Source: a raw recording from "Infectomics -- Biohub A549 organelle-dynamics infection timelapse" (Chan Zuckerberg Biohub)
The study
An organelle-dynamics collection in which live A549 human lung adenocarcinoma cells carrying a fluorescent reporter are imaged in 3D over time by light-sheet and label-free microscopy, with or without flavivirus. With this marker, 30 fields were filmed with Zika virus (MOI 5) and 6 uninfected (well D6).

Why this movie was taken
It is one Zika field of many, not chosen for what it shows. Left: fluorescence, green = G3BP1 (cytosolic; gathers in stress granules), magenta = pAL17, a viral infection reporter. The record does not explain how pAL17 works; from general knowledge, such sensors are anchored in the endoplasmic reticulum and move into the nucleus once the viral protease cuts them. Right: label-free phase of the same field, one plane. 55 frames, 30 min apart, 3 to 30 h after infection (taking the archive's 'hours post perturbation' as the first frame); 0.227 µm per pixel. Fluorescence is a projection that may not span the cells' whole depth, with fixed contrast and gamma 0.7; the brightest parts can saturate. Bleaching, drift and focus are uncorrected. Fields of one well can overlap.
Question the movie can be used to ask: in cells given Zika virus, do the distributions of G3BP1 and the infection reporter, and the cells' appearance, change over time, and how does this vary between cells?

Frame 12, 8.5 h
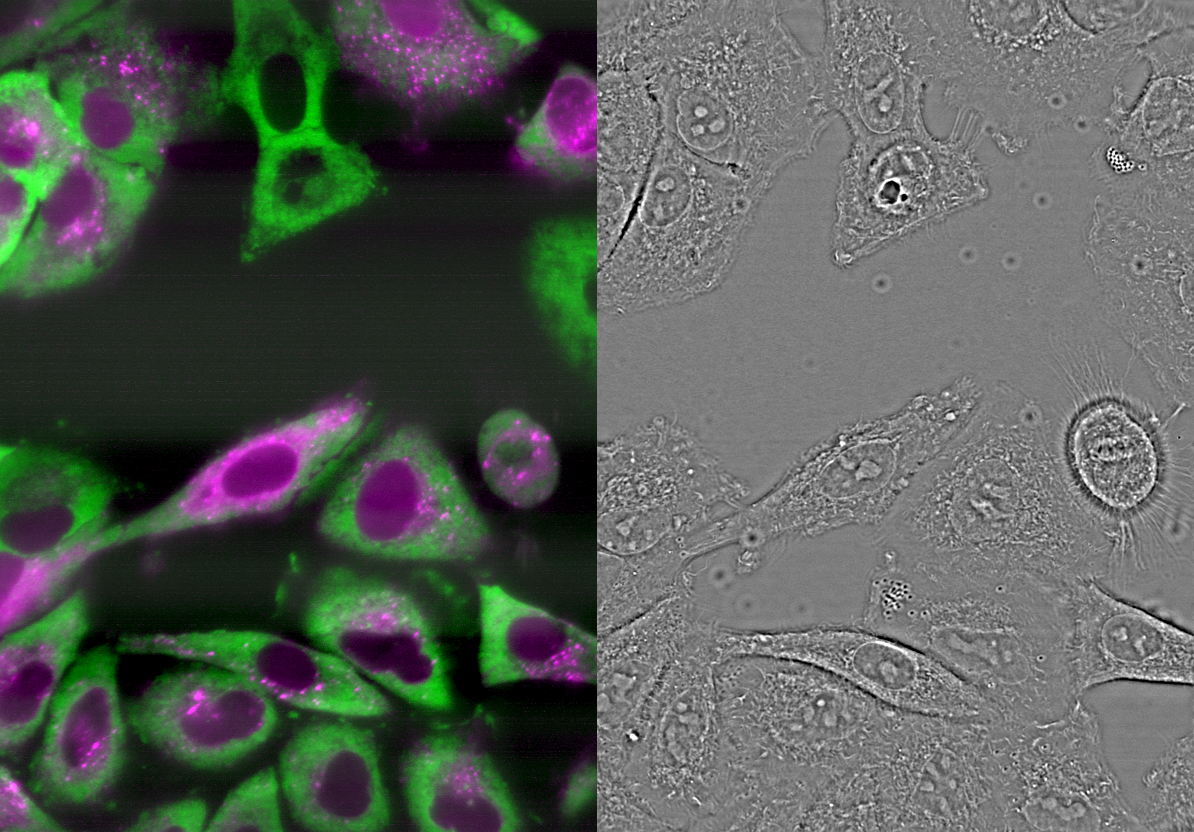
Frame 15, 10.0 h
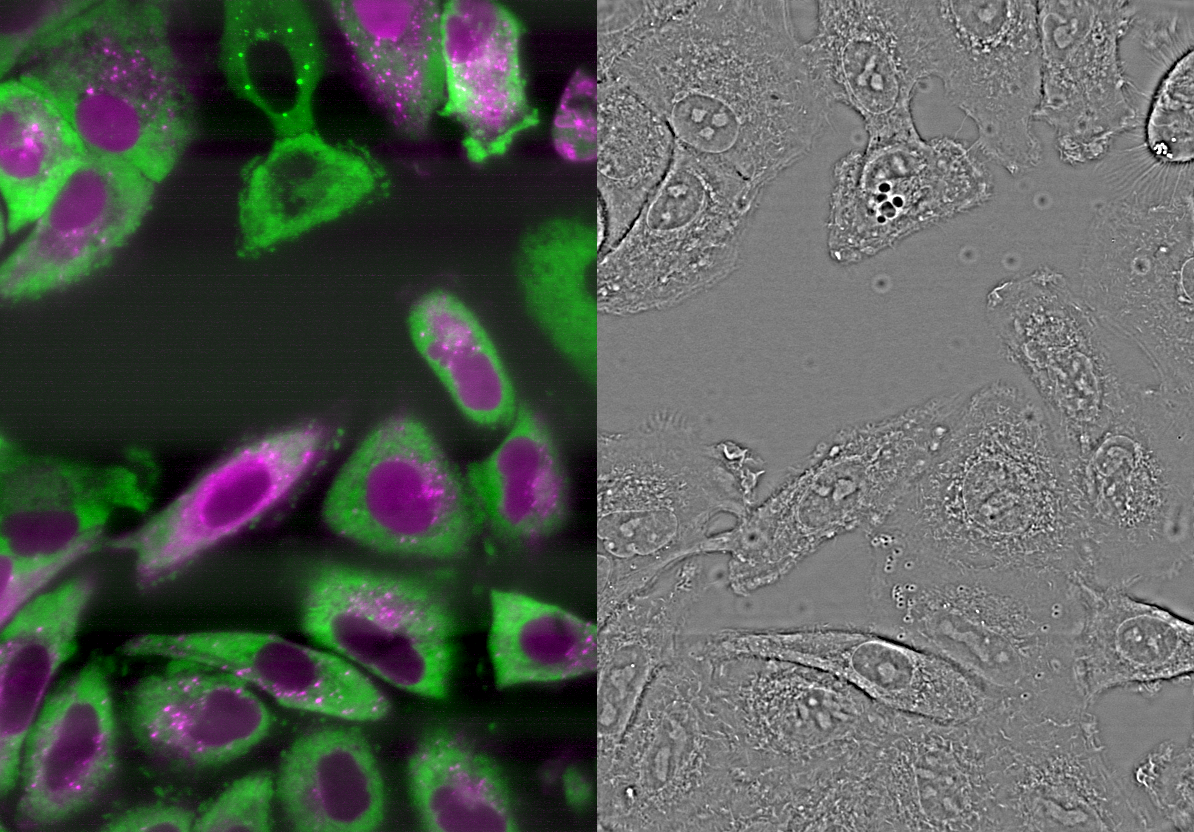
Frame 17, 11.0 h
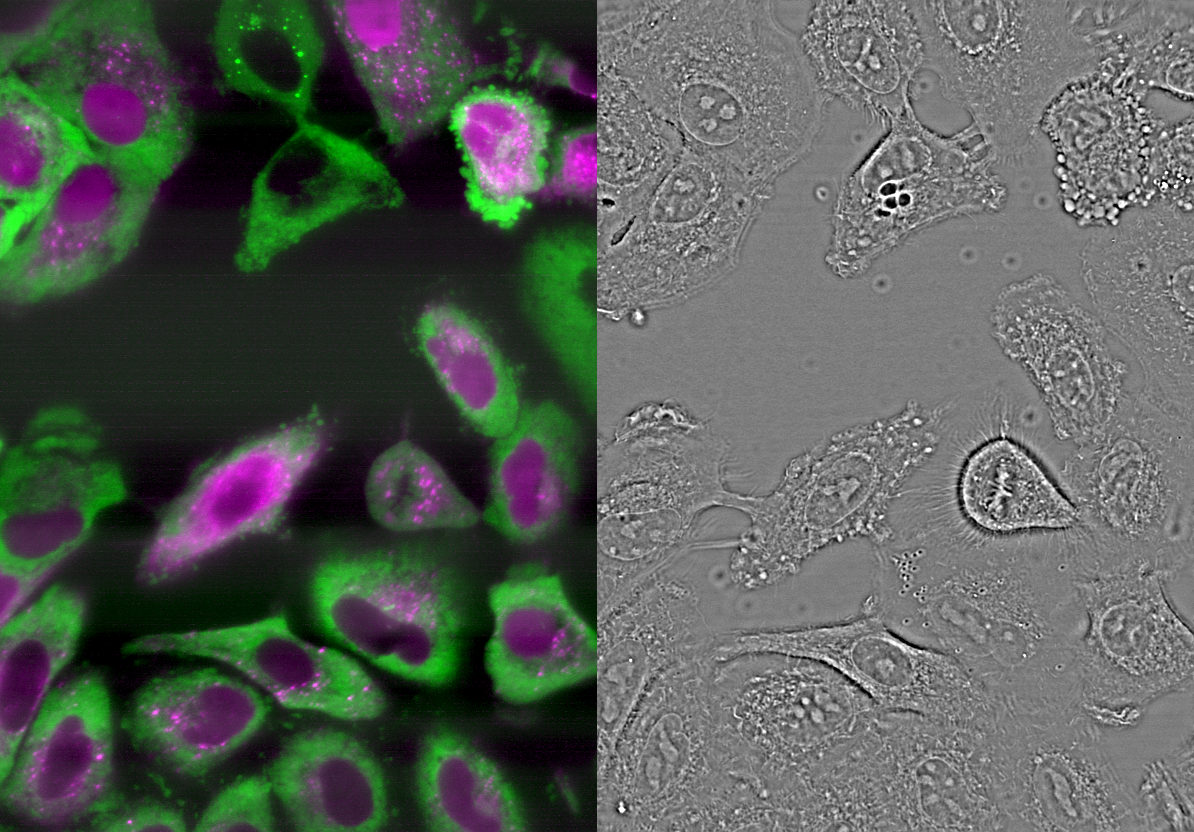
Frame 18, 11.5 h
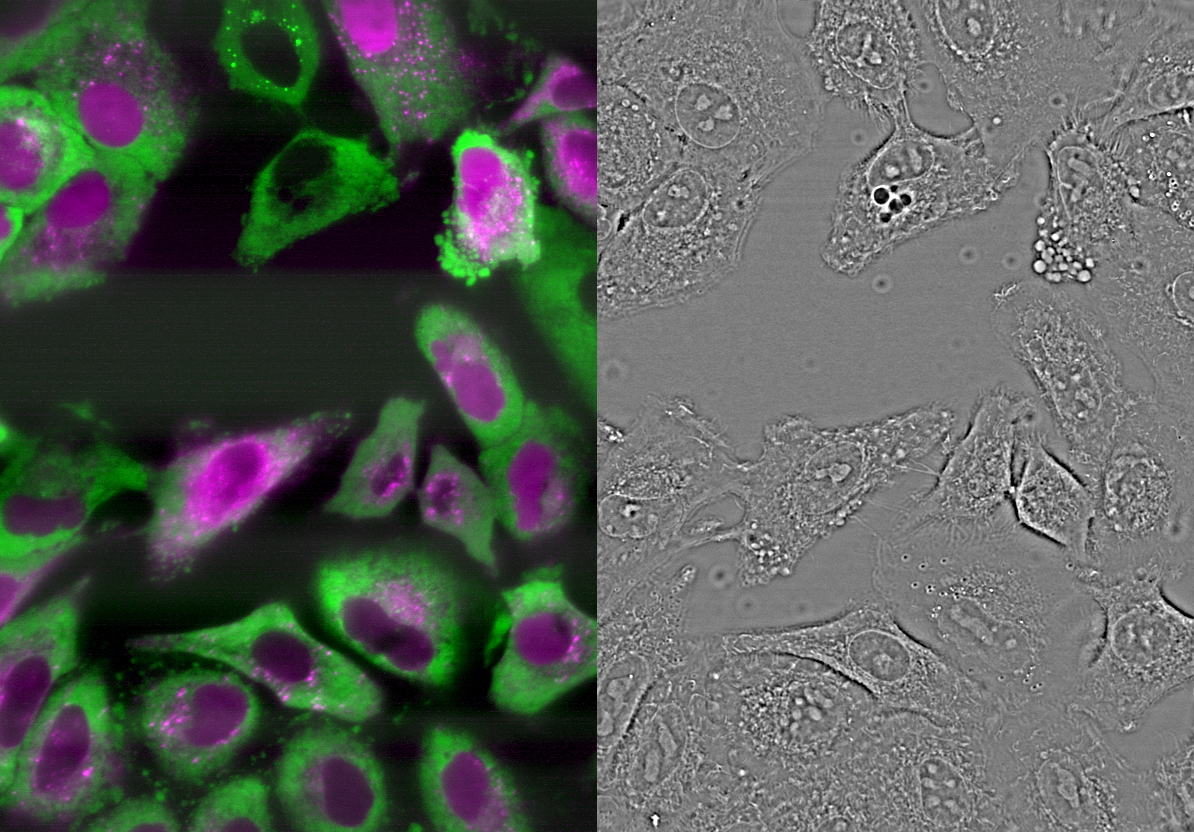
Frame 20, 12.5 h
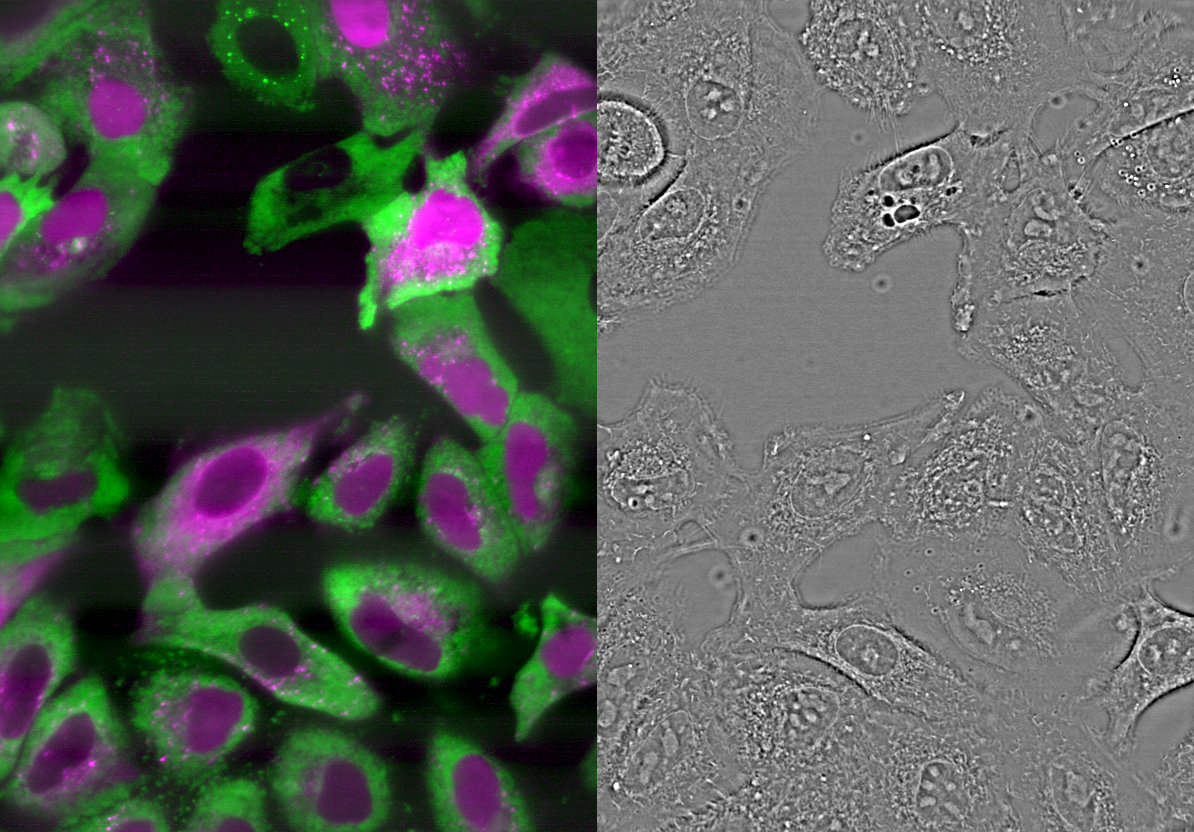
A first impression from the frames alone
Sister cells share survival or death but not the timing of their stress granules. Linking the notes by lineage gives a pattern they do not state. In the 9 h pair, one sister forms G3BP1 foci at 13 h and the other near 15 h; both build pools in nuclear hollows and both are alive at 30 h. In the 11.5 h pair, foci appear at 14 h and 15.5 h; both sisters die early, at about 21 h and 23 h. The central and slender lineages also give concordant sisters, all reporter-poor and granule-free. Inference: the load of virus or replication membranes inherited at division may set fate, while granule onset is noisier and depends on a threshold. The later-dividing pair came from a parent whose nucleus had already filled with pAL17, so dividing at a later infection stage may hasten death. Only two infected pairs can be followed, so chance agreement is quite possible.

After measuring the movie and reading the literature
Five of thirteen infected sister pairs split fates
Two pairs of sister cells in this Zika movie do share life or death as reported, but over five infected fields only 8 of 13 followed pairs did so, which is not clearly more than chance, so the proposed rule is not supported.

What failed comes first: the proposed rule, that sisters share life or death but not granule timing, did not hold beyond this movie, and the tests that could rescue it (contact-matched non-sisters; parental reporter at mitosis) were not run.

The first reader's facts are right. The pair born just after 8.5 h forms G3BP1 foci at 13 h and about 15 h, and both cells are unfragmented at 30 h. The pair born at 11.5 h forms foci at 14 h and 15.5 h; one cell fragments at 21 h, the other balloons at 22.5-23 h. The central lineage, however, is rich in cytoplasmic reporter, and it and the slender lineage divide too late to count.

I followed eleven more pairs, in B5, B6, C5 and D5. Of all thirteen, four survive, four die and five split. In B6 a cell with granules and a filled nucleus divides at about 10.5 h; one daughter bursts near 23 h, its sister persists to 30 h. In C5 one daughter dies 3.5 h after division, its sister 18.5 h later. Concordance is 8 of 13 against 48% by shuffling (p = 0.34; within wells p = 0.26), and death gaps are not significantly short (p = 0.23; 0.20). All these comparisons nevertheless lean towards alike, so a weak shared component remains possible.

Granule timing is not visibly the noisier trait. In the seven pairs with foci in both sisters, gaps are zero to two hours (p = 0.002 against all shuffles). But within wells p = 0.11, the seven were selected, two other pairs seem to have foci in one sister only, and two touching non-sisters here start closer together than either does to its own sister. Shared wells or contact could explain it.

Dividing with a filled nucleus did not doom both daughters: three such mothers each leave one alive, though each also loses one. Viral load, replication membranes and cause of death are unmeasured.

Could the imaging have produced this? Projection of limited depth and fixed contrast could hide foci or shift onset by a frame or more, and 30 min sampling limits timing; a cell leaving focus could mimic death, but most deaths leave visible debris or ballooning. Lineages and deaths of the two reported pairs are not explained so. An uninfected field shows no comparable change.

The record has no paper. Nearest known work is correlated sister death in drug-treated leukaemia cells (PMC6303304). What remains new is only the unproven hint about shared granule onset. Limits: thirteen pairs in five fields, scored by eye unblinded, two uncertain fates, censoring at 30 h.

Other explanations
(1) Virus load or replication membranes inherited at division set fate while granule onset is noisier (first reader): about 10%. For: pairs A and B, and the non-significant lean towards alike. Against: 5 of 13 pairs split; in the 7 pairs with foci in both, onset is not the noisier trait (mean gap 0.9 h). Load itself is untested.

(2) Dividing after the nucleus has filled hastens death: about 7%. For: pair B's mother looks more filled than A's (by eye, not quantified). Against: 3 mothers with filled nuclei by eye (B5 G, B6 c, B6 d) each leave one daughter intact at 30 h, though each also loses one; C5 d's mother has a dark nucleus, yet one daughter dies about 3.5 h after division. No matched comparison was run.

(3) Sisters share granule onset through a shared infection stage: about 20% likely to be true in itself. For: gaps of 0-2 h in 7 of 7 pairs with foci in both (p = 0.002 against all shuffles). Against: p = 0.11 within wells; those 7 were selected because both formed foci, and 2 other pairs show foci in one sister only as far as I could see (B6 c, D5 e).

(4) Well or local neighbourhood timing. For: the within-well null gap is only 3.0 frames, against 5.2 overall; A2 and B2 touch, are not sisters and start 2 frames apart, closer than either is to its own sister (4 and 3 frames). Not separated here.

(5) Misassigned lineages: under 5% for A and B.

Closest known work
Nearest opened: PMC6303304 (passages): leukaemia cells given vincristine; the time to death of sister cells is strongly correlated. Same: sister-sister death timing from live imaging. Differs: drug, no virus, far more cells; here no significant correlation is detected, in few pairs.
- PMC9640912 (passages): dengue protease-cleaved reporter moving to the nucleus in filmed single cells. Same: reporter principle. No daughter, division or death analysis in the passages returned.
- PMC6613768 (passages): fixed Zika-infected cells, about 10% with stress granules. No live imaging or lineage in the passages returned.
- PMC13497286 (passages): live G3BP1 imaging of granule onset with MHV and SFV, population means. Other viruses, no lineage in the passages returned.
- PMC12197577 (review of live Flaviviridae imaging): no match for daughter, cell division, mitosis or stress granule.
- PMC6418128 (abstract only): sister cells share transcriptional activity, no virus.
What is left as new: only an unproven hint that sisters in Zika infection share granule onset; no report of it was found, within PubMed Central titles and abstracts.

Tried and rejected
Tests needed but not run: contact-matched non-sister pairs for onset and death; parental nuclear reporter at mitosis against daughter death; blinded scoring; all 30 fields.

The first spot counter was dominated by texture and discarded; a full-frame version gave no output. The local-contrast version shows the onsets in A, B, F and G, and near frames 25-26 and 30 in D5 c and D5 b left, with false rises before onset (B1/B2 frames 19-21; D5 c upper frames 19-20). It fails for the C5 c lower cell and D5 b lower cell, whose onsets were read by eye.

I first read B5 F as one dead, one alive; the close view shows the left sister gone at frame 27 with pale remnants, the later bright cell being a third cell. It is scored both dead, less certain.

Left out: B6 b (sisterhood uncertain; seems to die at about frames 38 and 42, which would agree with the claim); a B5 cell pair at upper right where one nucleus fades and the other stays (division not clearly seen); B5 E and others that left the field; pairs that stayed uninfected-looking. Fates were visible when I chose pairs, so selection bias is possible.

